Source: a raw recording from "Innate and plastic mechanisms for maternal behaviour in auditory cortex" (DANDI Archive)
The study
The authors image calcium in excitatory or inhibitory neurons of the auditory cortex of female mice while playing tones, recorded pup distress calls and calls morphed to be faster or slower. Virgin females can learn to retrieve pups while co-housed with a mother and litter; the study asks how much cortical sensitivity to calls is innate and how pup experience and oxytocin shape it.

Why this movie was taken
It is one of many recordings in the collection, a baseline from mouse NV60 (C57BL/6), a pup-naive virgin imaged before co-housing; the same mouse was also imaged after it began retrieving pups. One grey panel shows in vivo two-photon imaging of excitatory neurons with a calcium indicator (type not recorded); a cell brightens as calcium rises with firing. Tempo-morphed calls were played, but sound times are not stored. The clip is an excerpt (raw frames 341-574 of 1220), 230 frames about 0.26 s apart, 0-58.62 s. A 5-frame (1.3 s) running mean and slight smoothing blur brief events. Fine flicker is photon noise. Motion and bleaching are uncorrected; contrast is fixed; scale is not recorded; the picture may be rotated or mirrored.

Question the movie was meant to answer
Do excitatory neurons in a pup-naive female's auditory cortex change in calcium while morphed calls are played, and which cells and when?

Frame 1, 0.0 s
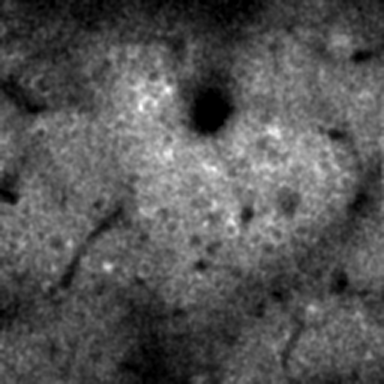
The field is a patch of auditory cortex in a living, pup-naive female, where excitatory neurons carry a calcium indicator. Their cell bodies appear as small rings because indicator fills the cytoplasm but is apparently largely kept out of the nucleus, and the mottled glow between them is neuropil, the dense mesh of dendrites and axons. Blood vessels contain no indicator: one large vessel, probably penetrating the cortex, is cut nearly crosswise as a black disc, while thinner vessels run through the plane as dark strips. The broad dim zones may lie beneath surface vessels that absorb light.

When an excitatory neuron fires, voltage-gated channels admit calcium, the indicator brightens, and the signal decays over hundreds of milliseconds to seconds as calcium is pumped out. In auditory cortex generally, sounds often drive sparse subsets of these cells. The experiment asks which ones respond to pup calls sped up or slowed down, before this female has lived with pups.

At this moment most cell bodies barely stand out from the neuropil, consistent with low activity. A few are brighter, including a cluster beside the large vessel and a clear ring near a smaller dark vessel profile. One frame cannot separate recent firing from strong indicator expression, so these serve as the baseline.

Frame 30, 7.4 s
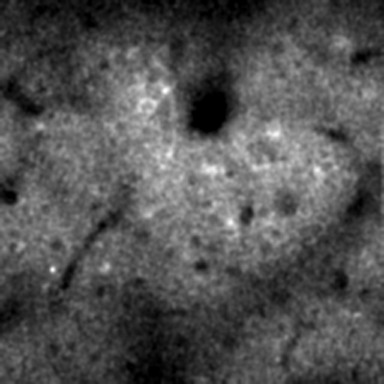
Single excitatory neurons are firing in brief, isolated bouts while the population around them stays quiet. One cell beside the thin vessel on the far side of the dark band, faintly visible at the start, more than doubles in brightness by 1.0-1.8 s, has lost half of that gain by 2.6 s and is back to its resting glow by about 3.6 s. This rapid rise and slower fall fits a burst of spikes that let calcium in, followed by clearance, so its initial glow was probably the start of this event rather than strong expression.

From about 4.6 s two elongated patches below the large vessel light up together, peak near 5.6 s at about half above baseline and are gone by 6.7 s. The tissue holds still meanwhile, which favours calcium entry. Their shape suggests stretches of dendrite, or obliquely cut cell bodies, perhaps from one neuron. A small spot near the oblique vessel is bright at 7.4 s, probably a process or the edge of a cell.

Several rings blur near 4 s and again by 7.4 s, when a fine process appears beside the large vessel, so the plane shifts briefly between these events. Without sound times, none can be called a call response.

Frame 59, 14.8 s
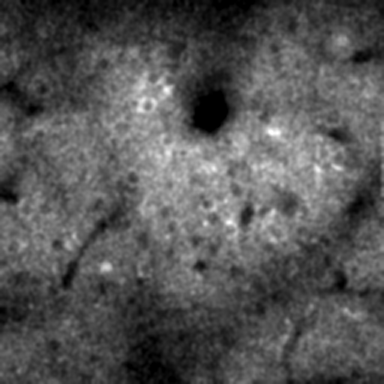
Different excitatory neurons take turns firing, so activity stays sparse and asynchronous rather than sweeping the population. A ring-shaped cell beside the small dark vessel profile, visible from 8.7 s, brightens along one side between about 10.5 and 12.0 s and has dimmed by 12.3 s, its nucleus staying dark. A second cell, at the edge of the dark band, reaches half its rise near 11.0 s, peaks at about twice its resting brightness at 11.8 s and is gone by 13.6 s. Both events occur while the tissue is steady, so short spike bursts with quick calcium clearance explain them best.

The compact cell near the oblique vessel behaves differently. It rises from 12.5 s by about a quarter, broadens at 13.1-13.6 s and is weaker by 14.8 s. Between about 13.0 and 14.3 s the tissue shifts, probably in depth, blurring rings and the small vessel profile, so a wider section through the cell could produce part of this rise. The bright body beside the large vessel also strengthens then, for the same possible reason. The neighbouring ring cluster stays bright throughout, which favours strong expression or sustained calcium over a single burst. The spot seen at 7.4 s has largely faded by 8.7 s; its origin remains uncertain.

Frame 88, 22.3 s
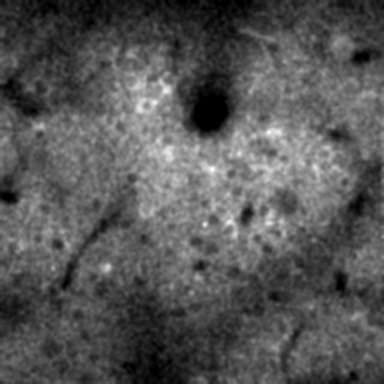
The excitatory population stays mostly quiet, but one compact cell probably takes in a little calcium as the tissue shifts. The compact cell near the oblique vessel brightens from 19.5 s, peaks at about a third above its resting level near 20.5 s and has settled back by 21.5-22.3 s. Rings blur between about 19.4 and 20.6 s, so a wider section through the cell explains part of this, although the cell is still bright and sharp at 20.7-21.0 s, when the plane is nearly back. A short spot beside the dark band brightens with it at 20.0 s and fades within a second.

A similar shift near 17 s brightens neither the compact cell nor that spot, so movement does not automatically make these cells shine. Tissue movement still explains the changing outlines elsewhere: the ring beside the small vessel profile is distinct at 18.4 s, indistinct at 19.7 s and clearer again by 21.0 s. By 22.3 s many dark, round profiles, probably nuclei or unlabelled cells, stand out, and a thin process appears beyond the large vessel. The cluster beside the large vessel stays bright, still favouring strong expression. No group of cells spread across the field brightens together.

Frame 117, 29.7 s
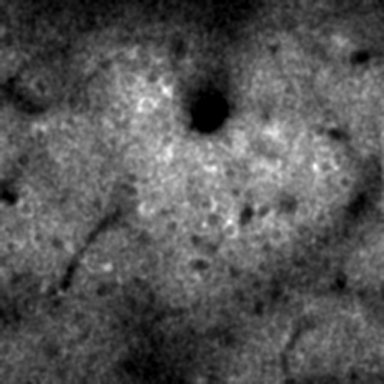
The excitatory population stays quiet: no cell body shows a clear flash followed by decay, and no group brightens together. If calls played here, they drove no strong shared response among these cells, although weak or very brief responses could be hidden by the averaging.

The ring beside the small dark vessel profile is the best test of firing against movement. Its outline is clear at 24.8 s, vaguer at 27.1 s and distinct again at 29.7 s, with a bright point on its rim at 28.4 s. Dark profiles next to that vessel also change over the interval, and the thin process beyond the large vessel is nearly gone by 23.6 s. Indicator-free structures cannot report calcium, so tissue movement probably accounts for much of this, though a small calcium rise at the rim remains possible.

The compact cell near the oblique vessel brightens modestly again around 27-28 s, while the cluster beside the large vessel remains bright, consistent with strong expression or sustained calcium.

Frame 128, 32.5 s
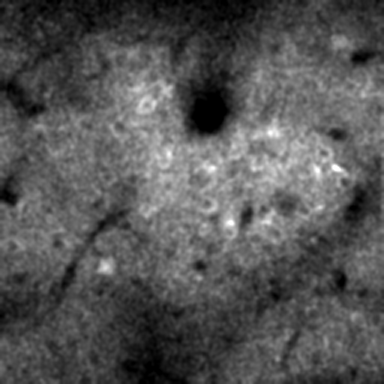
Calcium may be rising in a small cluster of excitatory neurons beside the dark band, after about two quiet seconds. One bright spot there, visible at 29.7 s and overlooked in my last note, fades by about 31 s. At 32.5 s it returns along with a brighter, elongated neighbour that was inconspicuous at 32.0 s. Such an abrupt rise, despite the averaging, could mean spiking in neighbouring cells or in processes of one neuron.

Tissue movement is a strong rival explanation. Between 32.0 and 32.5 s the small vessel profile changes shape, nearby rings sharpen, and the compact cell near the oblique vessel becomes a broader patch, as if a different depth of its body had entered the plane. Decay while the vessels hold still would favour firing. The body below the large vessel brightens modestly around 31.2-31.5 s, before this shift, so a small calcium rise is possible there. Most other cells remain quiet, with no population-wide response.

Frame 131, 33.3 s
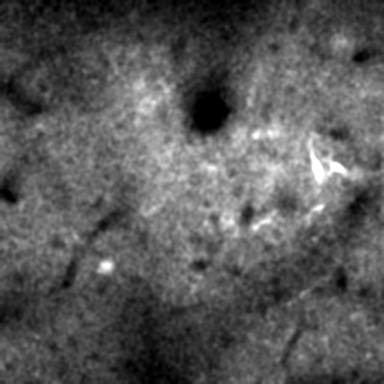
Several excitatory neurons beside the dark band probably fire strongly together, just as the brain shifts. From 32.5 to 33.3 s the two spots there become intense tapered bodies, and one gains a long process, as expected when calcium enters a neuron's body and thick dendrite. Within the same second, oblique streaks near the small vessel profile brighten, as do a spot next to the body below the large vessel, the compact cell and the diffuse neuropil beyond the pair, by about 5%. This is a small local group, not a population-wide response.

The tissue certainly moves: rings beside the large vessel lose their outlines and the oblique vessel changes its visible course. Yet similar shifts near 13-14 and 20 s left the larger tapered body dark and lit the smaller one weakly at most, so a different depth alone is an unlikely explanation, though it may have helped bring these processes into view.

A single cause could do both. In other mice, brief whole-body twitches, spontaneous or triggered by tones, accompany altered firing in a subset of auditory cortical excitatory neurons (PMC13326863). Whether a call did so here cannot be told.

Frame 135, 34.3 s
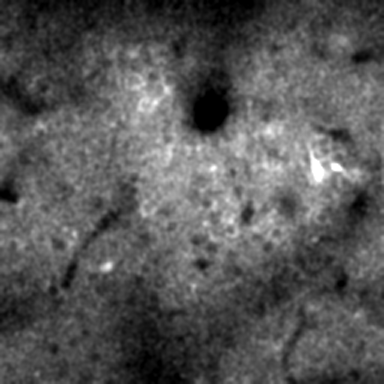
The bright neurons beside the dark band probably still hold calcium from their burst, because they stay bright after the tissue has returned. Rings regain their outlines beside the large vessel and around the small vessel profile by 34.0-34.3 s, and the oblique vessel and the thin vessel beyond the band become easier to follow, a change that calcium cannot cause. The cortex has therefore settled back close to its earlier depth, where both bodies were inconspicuous at 32.0 s.

The tapered pair nevertheless remains intense at 34.3 s. The larger body is still at the display's limit, so any early decay is hidden; the smaller has begun to dim, its process shortens and the bridge between the two weakens. Diffuse glow beyond the smaller body fades slowly too. The running mean could prolong these signals by about half a second but hardly more.

The oblique streaks near the small vessel profile fall faster, mostly by 34.0-34.3 s, and the fine process across the dark band is lost. Those thin structures could clear calcium sooner or slip out of the plane, and both may contribute. No other cell shows a convincing flash.

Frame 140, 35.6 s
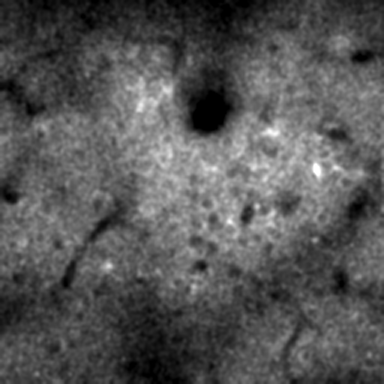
The neurons beside the dark band are probably clearing calcium after their burst. The larger of the tapered pair loses its long process, drops below the display limit after about 34.8 s and shrinks to one compact core by 35.1 s, still well above its level at 32.0 s. Its partner fades from a bright body to a faint process over the same period, and the diffuse glow beyond it declines slowly. Most of this happens while the tissue is steady at nearly its earlier depth, which favours clearance over the plane sliding off the cells.

A short streak between two dark round profiles near the small vessel profile lights from about 34.5 s, peaks at 35.1 s and is gone by 35.8 s. Its duration roughly matches the averaging window, so a very brief calcium rise in a dendrite or cell edge is possible.

A smaller tissue shift begins near 35.3 s: the vessel strip above the pair shortens and a thin dark branch emerges beside the large vessel by 35.6 s. It may contribute to the last changes. The compact cell near the oblique vessel dims back towards its usual brightness, and no population-wide response appears.

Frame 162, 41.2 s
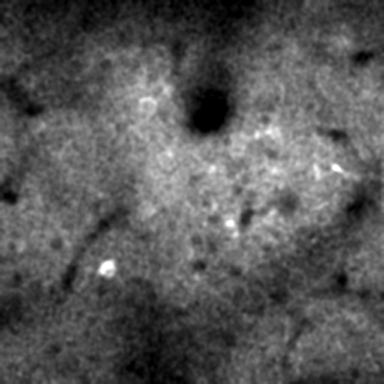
Neurons beside the dark band finish clearing calcium and then probably fire again. The surviving core of the tapered pair fades steadily, from intense at 35.6 s to a faint process by 39.4 s, while the plane is mostly calm apart from a small shift near 36 s. A gradual loss over three seconds or so, during which nearby rings stay recognisable, is what calcium clearance would produce.

The compact cell near the oblique vessel starts to brighten at about 40.4 s, shortly before the tissue visibly moves, and by 41.2 s it is a broad, intense body. Its early start favours firing, although a wider section through the cell probably adds to it. Between 40.7 and 41.2 s rings dissolve, dark round profiles fade and the oblique vessel blurs as the cortex shifts again. The pair's smaller member then brightens and gains a short process, and spots beside the small vessel profile and below the large vessel join it.

Much of the local group seen near 33 s is therefore returning, except that the larger tapered body stays weak. A shift to the same depth should have revealed both bodies alike. Whether a call or a body movement prompted this cannot be judged.

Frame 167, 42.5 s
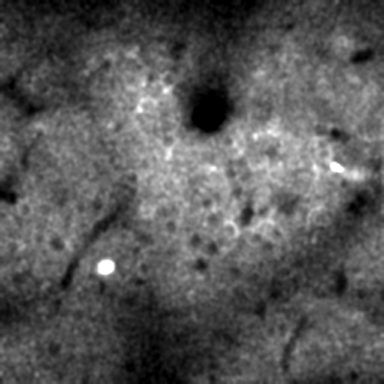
A local group of neurons near the dark band reaches its second peak of activity, and its calcium then outlasts the tissue shift. The smaller tapered body enlarges and extends its lit process until about 42.0-42.2 s; the oblique streaks, the spot below the large vessel and the neuropil beyond the pair, up about 7%, peak with it. The same set brightened near 33 s, so these cells may share an input, although the larger tapered body now takes little part.

From about 42.0 s the cortex moves back toward a depth that cuts through the middle of many cell bodies: rings reappear beside the large vessel, dark round profiles return and the oblique vessel sharpens. The bright spot beside the small vessel profile opens into a ring by 42.5 s, and a streak nearer the dark band becomes part of a ring's rim. Both were probably the edges of cells cut off-centre, so depth does shape what is seen.

The compact cell near the oblique vessel becomes a rounder, uniformly intense body and does not fade as the rings return. That strengthens the case for raised calcium, but its brightness is clipped.

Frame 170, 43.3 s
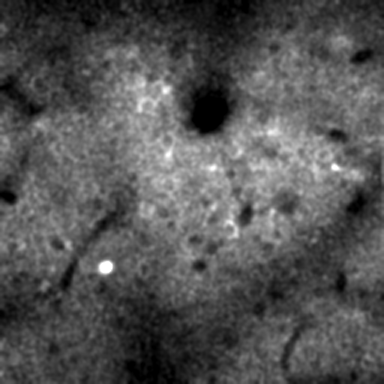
The neurons that just lit up are probably clearing calcium while the plane holds steady. The smaller tapered body shrinks from 42.5 s to a small spot by 43.3 s, and its process and the diffuse glow beyond it dim alongside. By 42.5 s a neighbouring cell body is already resolving into a clean ring, the vessel profile above is fuller and the thin vessel beyond the band shows a sharper curve, so most of the tissue's return precedes this fade. The running mean explains part of the lag, but the glow is still well above its resting level at 43.3 s, which favours clearance over the cell leaving the plane.

The cell rim near the small vessel profile breaks up by about 43.0 s, while the ring on the vessel's other side persists with uneven bright points, so neither shows a clear spike-driven flash.

The compact cell near the oblique vessel contracts slightly but stays intense, more than a second after the tissue settled. Prolonged or repeated firing would keep its calcium high like this; a narrower section could account for the smaller outline.

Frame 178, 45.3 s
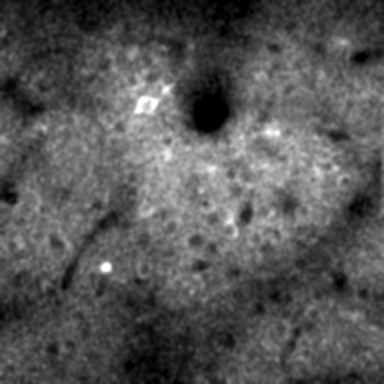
Two excitatory cell bodies probably fire in turn near the large vessel. The first is the ring below it, on the side away from the dark band. Between 43.5 and 44.0 s its rim and the bright body touching it brighten together by about a quarter to a third, hold through 44.8 s and have faded by 45.1-45.3 s. The nucleus stays dark and the tissue is steady, so calcium entry explains this well. Its duration roughly matches the averaging window, so the true event may have been much shorter. The adjoining body could be a second cell or part of the same neuron.

One ring in the persistent cluster then strengthens from about 44.3 s and is intense from 44.8 to 45.3 s, so strong expression alone no longer explains its brightness. Refocusing contributes little to this rise, because the plane holds until about 45 s; by 45.3 s the thin vessel beyond the band begins to break up.

The smaller tapered body's last spot disappears, and the compact cell slowly loses brightness in this steady plane, which fits calcium clearance. No population-wide response appears.

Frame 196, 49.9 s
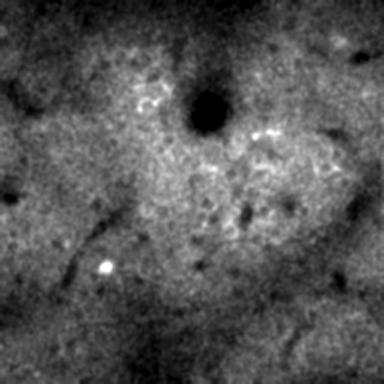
The ring cell in the cluster beside the large vessel probably finishes clearing calcium from its burst, just as the brain makes one of its largest shifts in the clip so far. Its rim fades through 46.1 s and is much dimmer by 46.8 s. Between about 45.6 and 47.2 s many rings blur, so the exact decay is uncertain, but by 47.5-48 s the plane has returned and the ring shows only its usual moderate glow. The calcium has therefore fallen, and steady expression probably supplies the rest.

This shift leaves the tapered cells beside the dark band and the spot across the large vessel dark, which further supports their having fired near 33 and 42 s rather than simply entered the plane.

The compact cell near the oblique vessel dims steeply around 46.6-47.4 s and is lowest near 48.2 s. It then surges from about 48.9 s and is intense by 49.4-49.9 s, alongside another tissue shift. Firing is likely, since the larger shift at 46 s brought no such rise. Across the large vessel from the cluster, the spot seen at 33 and 42 s brightens again at 49.9 s beside a persistently bright body, probably a process or cell edge gaining calcium, though depth may contribute.

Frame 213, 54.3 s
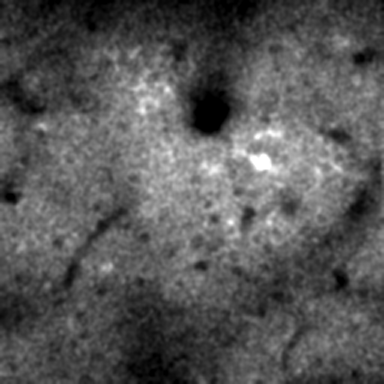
A neuron across the large vessel from the cluster probably fires strongly near the end of this interval. Its body, just below the pair of bright spots, begins to brighten at about 53.3 s and is intense by 54.3 s, with short tapered extensions that may be dendrites. The small vessel profile changes shape and its neighbouring ring dissolves by 53.5 s, so the tissue shifts at the same time. But a comparable shift at 46 s left this body dark, and in another baseline recording of the same field the same body lights intensely for seconds in a steady plane. Movement may add to the signal; spiking is the better main cause.

Earlier, the compact cell near the oblique vessel clears calcium, helped by refocusing. It falls steeply from 50.2 to 51.5 s, then more slowly to a faint patch by 53.5-54.3 s. A ring beside the small vessel profile sharpens during the early fall, but dimming continues while the oblique vessel keeps its course.

The spot across the large vessel fades by 52.2 s and brightens fully again at about 54 s, both times during a tissue shift, so its calcium and its depth cannot be separated. No population-wide response appears.

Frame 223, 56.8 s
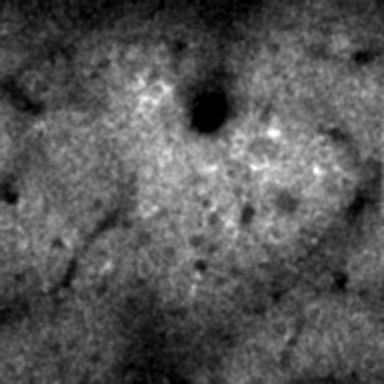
The intense neuron across the large vessel from the cluster probably clears its calcium, while the tissue drifts partly back. It stays intense through 55.0 s, drops steeply by 55.5 s and by 56.1 s only a thin curved rim remains, which persists to 56.8 s. A fall within about a second is fast, but the same cell dims as quickly after a moderate event in another baseline recording of this field, with the plane steady, so clearance alone could produce it. The rim that remains is where its cytoplasm would show around an unlit nucleus.

The surrounding tissue changes too: a small ring resolves beside the body by 56.1-56.3 s, a ring in the cluster sharpens from 55.5 s and the small vessel profile narrows. Some of the loss, especially of the short extensions, may therefore come from refocusing.

The neighbouring body nearer the large vessel condenses from an arc to a compact bright spot by 56.1 s, probably another section through it, although a calcium rise is possible. A compact spot beside the dark band, at the site of the larger tapered body, strengthens by 56.8 s. No population-wide response appears.

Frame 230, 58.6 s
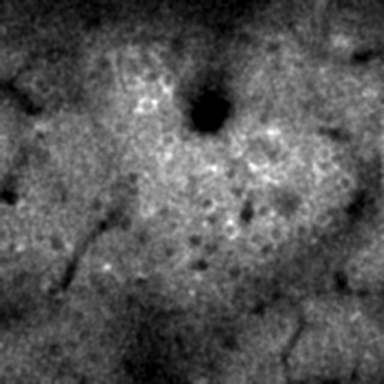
The excitatory population ends the clip quiet, with small changes that movement can largely explain. Between 57.3 and 58.1 s the tissue returns to a plane that cuts more cell bodies through their middles: the ring beside the small vessel profile closes around a dark nucleus, other dark round profiles sharpen nearby, and the thin vessel beyond the dark band becomes continuous.

A compact spot near the edge of that band is brightest at about 57.0 s and fades by 57.9 s into the rim of a ring. It lies at the site of the larger tapered body that lit near 33 s, so a weak calcium rise there is possible, as is a cell cut off-centre. The curved rim left by the intense body gains a bright, irregular extension where the two elongated patches flashed at 5 s. They may be parts of one neuron or of close neighbours, faintly active or simply back in focus. The compact cell near the oblique vessel sharpens slightly, which focus alone could explain.

Across the clip, firing is best supported in a few single cells in steady tissue and in a small group that lit together near 33 and 42 s. Without sound times, call sensitivity in this pup-naive female cannot be judged.

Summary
Excitatory neurons in this pup-naive female's auditory cortex carry a calcium indicator. Spikes admit calcium and brighten the cell, which then dims as calcium is cleared. Through the clip most cells stay quiet while single cells fire in turn: one beside the thin vessel (0-3.6 s), two elongated patches below the large vessel (4.6-6.7 s), two cells at 10.5-13 s, a ring below the large vessel (43.5-45.1 s) and a cluster ring (44.3-46.8 s).

The tissue also shifts briefly about a dozen times, roughly every 3-6 s, probably in depth. Near 33 and 42 s a small group beside the dark band, including tapered cells, brightens during such a shift. Comparable or larger shifts near 14, 46 and 54 s leave the tapered cells weak, so firing, not depth alone, probably lights them; their signal also outlasts the shifts. A body across the large vessel probably fires at 53.5-56 s, and the compact cell rises near 13, 20, 33, 41-46 and 50 s.

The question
The movie answers it partly. Some excitatory neurons change calcium. The cleanest cases, in steady tissue, are the cell beside the thin vessel, the patches near 5 s, the cell at the edge of the dark band (11.8 s) and the ring below the large vessel; the cluster ring rises in steady tissue but fades during a shift. The tapered pair, the compact cell and the body at 54 s are probable cases, partly mixed with movement. The compact cell stays intense from 42.5 to 45.3 s after the plane has returned.

Whether calls caused any of these events is not answered, because sound times are missing. No population-wide response appears, but averaging, uncorrected shifts and clipped brightness could hide or distort responses. One baseline excerpt also cannot show what pup experience changes.

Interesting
First, the compact cell brightens at five tissue shifts but not at others. In other mice, brief whole-body twitches, spontaneous or triggered by tones, accompany altered firing in a subset of auditory cortical neurons (PMC13326863). Movement, arousal or a call could therefore drive both the shift and the cell; a different section through the cell could add to it. I am fairly confident that calcium contributes, but not in the cause. Body and pupil video, sound times and a calcium-independent fluorophore would separate these.

Second, one cluster ring is bright throughout yet probably also fires near 45 s. It may combine high indicator expression with ordinary spiking, or have a raised resting calcium or firing rate. I am moderately confident in the event, but not in the cause of the baseline. Targeted electrical recording and a reference fluorophore would test this.

Third, much of the same local group lights near 33 and again near 42 s, although the larger tapered cell joins fully only the first time. Another baseline recording of this field shows both tapered cells lighting together again. They could share an input or a movement-related drive. My confidence that they fire is moderate, because each event overlaps a shift. Longer recordings with sound times, unclipped brightness and a structural depth stack would test whether they form a recurring ensemble.

